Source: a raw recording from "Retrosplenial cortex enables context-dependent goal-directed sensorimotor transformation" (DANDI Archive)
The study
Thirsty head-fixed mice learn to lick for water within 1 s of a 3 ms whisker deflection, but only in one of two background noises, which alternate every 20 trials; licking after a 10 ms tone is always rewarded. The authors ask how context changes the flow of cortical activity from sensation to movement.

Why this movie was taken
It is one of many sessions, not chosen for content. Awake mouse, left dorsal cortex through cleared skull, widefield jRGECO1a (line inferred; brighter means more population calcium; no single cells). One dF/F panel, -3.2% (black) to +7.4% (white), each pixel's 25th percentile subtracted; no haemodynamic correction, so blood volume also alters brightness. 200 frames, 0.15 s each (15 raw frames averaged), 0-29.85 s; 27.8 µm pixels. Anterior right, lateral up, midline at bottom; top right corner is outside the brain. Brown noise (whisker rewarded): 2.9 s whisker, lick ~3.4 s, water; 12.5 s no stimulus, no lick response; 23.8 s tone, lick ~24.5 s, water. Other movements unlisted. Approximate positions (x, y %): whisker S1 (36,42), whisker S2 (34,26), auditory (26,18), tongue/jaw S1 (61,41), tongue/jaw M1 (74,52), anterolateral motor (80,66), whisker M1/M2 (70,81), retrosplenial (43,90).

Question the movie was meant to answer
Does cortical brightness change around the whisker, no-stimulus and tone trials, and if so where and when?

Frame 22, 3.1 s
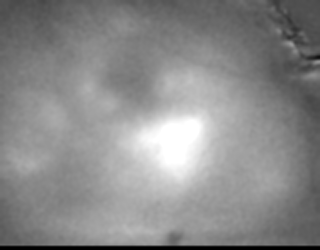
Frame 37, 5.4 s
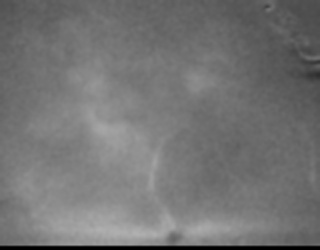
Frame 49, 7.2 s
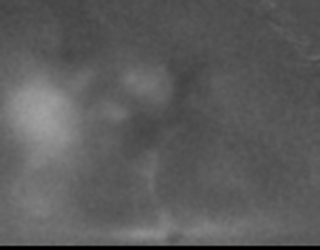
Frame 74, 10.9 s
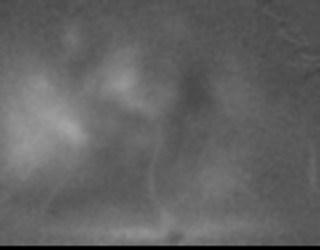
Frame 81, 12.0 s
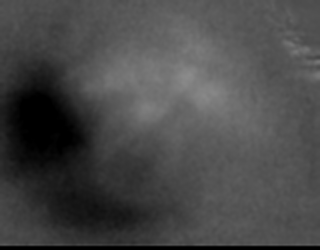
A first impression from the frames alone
The whisker sensory and motor areas form two relative holes inside the surge around licking, even when a whisker started it. At 3.1-3.3 s a lower pocket stays just lateral and anterior to the whisker S1 marker while its surroundings rise, and a similar low area lies near whisker S1/S2 at 24.6 s. At 4.2, 24.0, 24.6 and 25.5 s a rounded lower area lies close to the whisker M1/M2 marker, bordered by a brighter frontal arc that reaches anterolateral motor cortex. The notes report the two regions separately, but both whisker nodes are spared in both cue types. Movement and arousal usually raise whisker cortex, so selective sparing could mean the whisker network is gated out once licking is chosen, or simply that the whiskers are still. Relative sparing does not show inhibition, because whisker M1/M2 still rises above its own baseline.

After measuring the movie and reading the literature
Frontal dip real here, whisker-network sparing not shown
In both surges around licking in this recording, a small patch near the whisker motor area brightens less than its surroundings, but this appears in only some surges elsewhere and can occur without a listed lick, and the dim patch near whisker sensory cortex depends on the baseline chosen.

First, what could not be tested: trial averages, whisker and jaw video, and a whisker M1 map for this mouse are not supplied. The cause of what follows is therefore untested.

After the rewarded whisker touch and after the tone, the cortex brightened for 2-3 s. The first reader saw two dim areas and took them for the whisker sensory and motor areas being spared together.

The frontal one is real in this movie, in 2 of 2 surges. A patch at about (68,73)% rises 2.0-2.6% against 3.0-3.9% in a ring. All eight surrounding sectors are brighter once the surge is established, with or without baseline subtraction. Of 540 test centres, only 8 are enclosed by more than 0.2% in both surges, 6 of them here. It is not a decrease: its level is the cortical median, and it looks like a hole because the frontal arc, parietal focus and midline are brighter. Early in the whisker surge it is almost open medially.

The lateral one is weaker. The other 2 of those 8 centres are lateral, so a baselined low exists, but the minimum moves by about 20 px between trials, lies 0.6-1.2 mm from the functional whisker S1 peak, and mostly vanishes without baseline subtraction. Whisker S1 itself stays low after its early peak, but so does S2, and after the whisker auditory cortex too. Selective sparing is not shown.

Repetition is patchy. With one rule for all movies, 4 of 13 jRGECO1a surges show the frontal low under both baseline choices: two here and two in PB177, one of them without a listed lick. PB175 gives 0 of 4 and the laser session of this same mouse 0 of 2. Among the five listed lick surges, 3 show it. The same mouse's tone without a scored lick response looks similar by eye, but its enclosure depends on the baseline, so I no longer call it decisive. tdTomato never shows it, but has no comparable surge.

Frame averaging blurs timing but would not draw a lasting local low. Blood may deepen it later, as vessels and midline brighten.

The source paper focuses on the first 120 ms and does not describe this low in the passages read. All whiskers but C2 were trimmed, which alone might leave whisker cortex quiet. The nearest work opened, PMC8285666, ascribes widespread activity before licking largely to movement; PMC6859494 finds whisker M1 unnecessary for the lick. My inference is an unevenly repeated difference in how frontal areas join a probably movement-related surge. Gating of a whisker network is not supported.

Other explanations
These overlap, so the percentages do not sum to 100.
1) Whisker network gated out once licking is chosen: 7%. Against: a frontal low in a surge without a listed lick (PB177, 9.6 s), absent in 2 of 5 listed lick surges; lateral pocket off functional S1, moving and baseline-dependent. For: S1 falls fast after its peak.
2) Whiskers still or trimmed, so little input returns: 30%, compatible with the best explanation. For: trimming. Untested: no whisker video.
3) The low is only a valley between three bright features (parietal focus, frontal arc, midline): 45%. For: cortical median level, appears only in some surges, early medial opening. Against: 6 of the 8 doubly enclosed centres out of 540 are here.
4) Blood volume makes most of the frontal low: 15%. For: midline and vessels brighten from about 3.6 s as enclosure completes; no correction. Against: disc-ring difference begins at frame 22 or 161, fast for hyperaemia (established knowledge); tdTomato 0 of 1, but with no lick surge.
5) Weak indicator or optics locally: 5%. Against: quiet-period variance.

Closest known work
PMC8285666 (Esmaeili 2021), opened in passages: nearest. Whisker-to-lick widefield imaging through skull; whisker S1/S2 first, transient suppression of OROFACIAL cortex, then a widespread rise including wM1, wM2, tjM1, ALM, PPC and limb/trunk, largely ascribed to movements. Differs: the low area is orofacial and precedes a delayed lick. Left as new: only a patch near whisker M1/M2 rising less than its surround, in 4 of 13 surges.
PMC6859494 (Mayrhofer 2019), opened in passages: separates wM1 from tjM1; inactivating wM1 does not change hit rate, tjM1 impairs directed licking. Weaker wM1 involvement is thus expected; no hole described in those passages.
PMC13313688 (source), opened: early wM1/2 activation; no later low described in passages read.
PMC10102016, PMC5196025: search openings only, not opened; leads on whisker motor cortex gating and whisking initiation.

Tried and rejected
Local loss of indicator: quiet variance not reduced. Motion: shifts <=0.4 px in checked surge frames. Lateral hole fixed on functional S1: rejected. My earlier use of rec_16214011 as a decisive replicate: withdrawn, because its enclosure changes with baseline: 0.22 (frames 97-99) and 0.09% (100-106) around the fixed site, 0.13% (97-106) and -0.36% (whole event, automatic baseline), 0.20-0.50% unbaselined. Seed correlation to find whisker M1: weak (0.28, 0.22). PROCESSING: averaging 15 raw frames (0.15 s) can blend sensory and movement phases and limits onset timing; it cannot by itself draw a spatial low lasting over 1 s. Subtracting each pixel's 25th percentile adds a fixed map, which matters for the lateral low and rec_16214011 but not for the two frontal lows here. A single 30 s excerpt with two surges cannot give a rate; widefield mixes depth and scattered light.

